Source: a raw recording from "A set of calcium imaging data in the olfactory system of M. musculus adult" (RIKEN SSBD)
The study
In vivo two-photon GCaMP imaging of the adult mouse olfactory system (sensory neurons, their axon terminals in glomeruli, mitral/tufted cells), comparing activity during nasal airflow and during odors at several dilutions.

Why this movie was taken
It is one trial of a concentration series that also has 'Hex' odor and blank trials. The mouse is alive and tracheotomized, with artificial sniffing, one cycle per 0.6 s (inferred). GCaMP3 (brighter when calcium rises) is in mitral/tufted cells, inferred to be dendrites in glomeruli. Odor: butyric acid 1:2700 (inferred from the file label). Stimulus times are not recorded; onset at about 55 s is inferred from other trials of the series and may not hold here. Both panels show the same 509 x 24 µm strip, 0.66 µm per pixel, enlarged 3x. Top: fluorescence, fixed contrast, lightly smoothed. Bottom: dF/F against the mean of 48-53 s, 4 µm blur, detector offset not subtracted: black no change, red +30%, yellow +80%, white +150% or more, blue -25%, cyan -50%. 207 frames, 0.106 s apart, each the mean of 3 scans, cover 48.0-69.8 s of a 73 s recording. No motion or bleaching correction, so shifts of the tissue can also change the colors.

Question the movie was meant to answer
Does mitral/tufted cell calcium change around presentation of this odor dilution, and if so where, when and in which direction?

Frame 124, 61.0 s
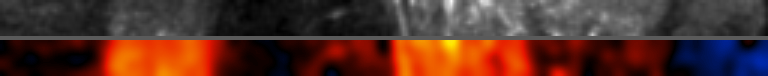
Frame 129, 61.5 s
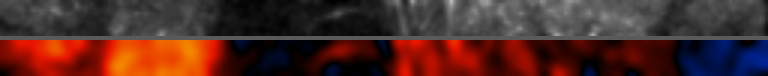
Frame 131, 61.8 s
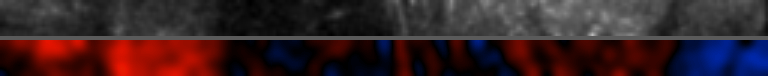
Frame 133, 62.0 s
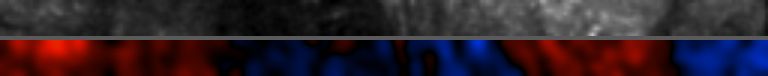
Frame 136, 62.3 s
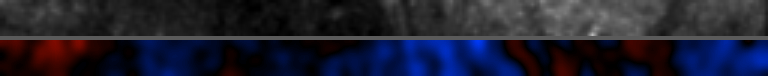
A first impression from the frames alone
Two glomeruli with nearly matched onsets shut down on different sniffs. Seen: both start in the same frame, peak at similar height (about 122% and 132%) and step down together. At 61.3 s the dim one makes almost a full wave, from about 43% to 73%, while the bright one holds near 36% and sinks to 18%. At 61.5 s the former is still strong and the latter mostly gone. Inference: a falling odor concentration may cross two receptor thresholds on successive sniffs, so that offset shows a sensitivity difference hidden at onset. Selective inhibition of the more strongly driven glomerulus is the alternative.

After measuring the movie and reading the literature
Two glomeruli drop out on different closing sniffs
In one trial, as butyric acid ended, one spot of mouse smell circuitry answered one more sniff at nearly full strength while a second spot, driven with it until then, answered only weakly; thinning odor is a likely but untested reason.

The cause could not be tested: odor at the nose was not recorded, no other butyric trial could be opened, and the four other movies do not excite the bright glomerulus. What follows rests on one sniff, two glomeruli, one trial.

During butyric acid one glomerulus in dim neuropil (DIM) and one in bright neuropil (BR) turn on within the same frame and follow every artificial sniff together. At about 61.1 s they part. DIM makes another wave, 84 units against its usual 92.8 +/- 4.3; BR makes 6 against 64.2 +/- 3.4. The BR/DIM ratio, 0.59-0.89 on nine earlier sniffs, drops to 0.10. The split fills both glomeruli and appears in both halves of the strip. Motion, saturation and repeated frames do not explain it. Simulating the three-scan average and indicator decay with unchanged drive gave no loss. The observation is real.

Two corrections. BR did not miss the sniff: with indicator decay removed, its peak drive was about 0.40 of normal and whole-sniff drive 0.22. And onset did not hide the difference: in odor DIM leads BR by 35-48 ms, less than half a frame.

DIM's last wave keeps its height but rises 35-42 ms late, more than simulated sampling error. A diluted odor would do this to a sensitive glomerulus and shrink a less sensitive one. I put falling concentration meeting different sensitivities at about 45%.

Evidence against this is substantial. BR is not measurably late, although dilution should delay it. Its raw rise is below most of its own airflow-only rises before odor. Right afterward both glomeruli lose their airflow drive, and BR's rhythm is reduced more. A left glomerulus starts a large rise in the very frame where BR fails, so adaptation or inhibition of BR, about 40%, is nearly as likely and may act together with falling odor. That left glomerulus jumps at this time in 3 of 4 odor trials, which supports an odor-off there; it does not in Hex 1:900, and the blank reaches its control maximum.

The probable source paper, a 2017 Neuron article, was not readable, and its Figure 6 or S6 may plot this trial. The nearest paper opened, PMC6397952, already shows mitral/tufted cells responding to concentration change between sniffs; others show glomeruli differing in plume following (PMC8127944) and latency covarying with drive (PMC12236928). What is left is a single calcium example at odor end. A butyric dilution series with repeats, and receptor-axon imaging on the closing sniff, would decide between sensitivity and suppression.

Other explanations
1. BR more adapted or selectively inhibited at odor end, alone or together with falling odor (about 40%). For: BR sits about 20% below baseline afterward and its airflow modulation falls from 8.8 to 1.9, against 13.9 to 6.3 in DIM; BR goes below baseline during Hex. L begins rising in frame 126 (3 to 20), the very frame in which BR fails, so inhibition from that or another odor-off-activated glomerulus is not excluded by timing. My earlier point that L peaks too late is withdrawn. Against: it does not by itself explain DIM's late rise.
2. DIM's last wave boosted by an odor-off response (about 5% as main cause). For: DIM rises 37-53 on this sniff in the three Hex trials, against 15-48 on surrounding sniffs. Against: below 84, and BR's loss remains unexplained.
3. Valve closing mid-inhalation, cutting the later glomerulus (about 5%). For: BR is driven later. Against: DIM's loss is at the start of the sniff. BR's remaining wave is too small to use.
4. Processing artefact: sampling, decay, motion, saturation, splice (under 2%).
5. Indicator ceiling in DIM masking a smaller input: could contribute to the sensitivity reading; DIM went higher earlier, so no hard ceiling.
GR, the third glomerulus, keeps a wave of 11 against 21, but makes waves of 8-29 afterward and 3-19 before odor. Its last wave is airflow-sized and decides nothing.

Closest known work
Nearest: PMC6397952 (opened). Mitral/tufted spiking reports concentration change from one sniff to the next, most such cells firing less after a decrease, with adaptation proposed. Same: single-sniff response to an apparent fall in odor. Differs: spikes and controlled steps. Left as new: only one example, in glomerular calcium, of two co-driven glomeruli parting on one closing sniff.
PMC8127944 (opened): glomeruli differ in following plume concentration; wide field, plume onset and offset excluded from the analysis.
PMC12236928 (opened): larger responses are earlier across concentrations; concerns odor onset.
PMC6597857 (opened): artificial inhalation, diverse mitral/tufted latency and duration; passages read do not treat odor end.
PMC3578271 (opened): OFF responses in juxtaglomerular cells, related to L's rise, not to the split.
PMC9352350 (abstract only): glomeruli defined by the odorants they are most sensitive to.

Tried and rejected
Sampling and indicator decay (simulated with unchanged drive); motion and saturation; GR as a third sensitivity rank; Hex trials as repeats (BR not excited). Withdrawn: the claim that L peaks too late to inhibit BR (its rise starts in the same frame). BR's half-rise on the last sniff is unreliable (103 or 131 ms by interpolation). Absolute phase was not compared across movies. In the pre-odor airflow rhythm the DIM/BR order is unsteady between trials (BR leads in 2 of 5, DIM in none clearly counted), so it was not used as evidence. The first registration call failed and was replaced by block matching.

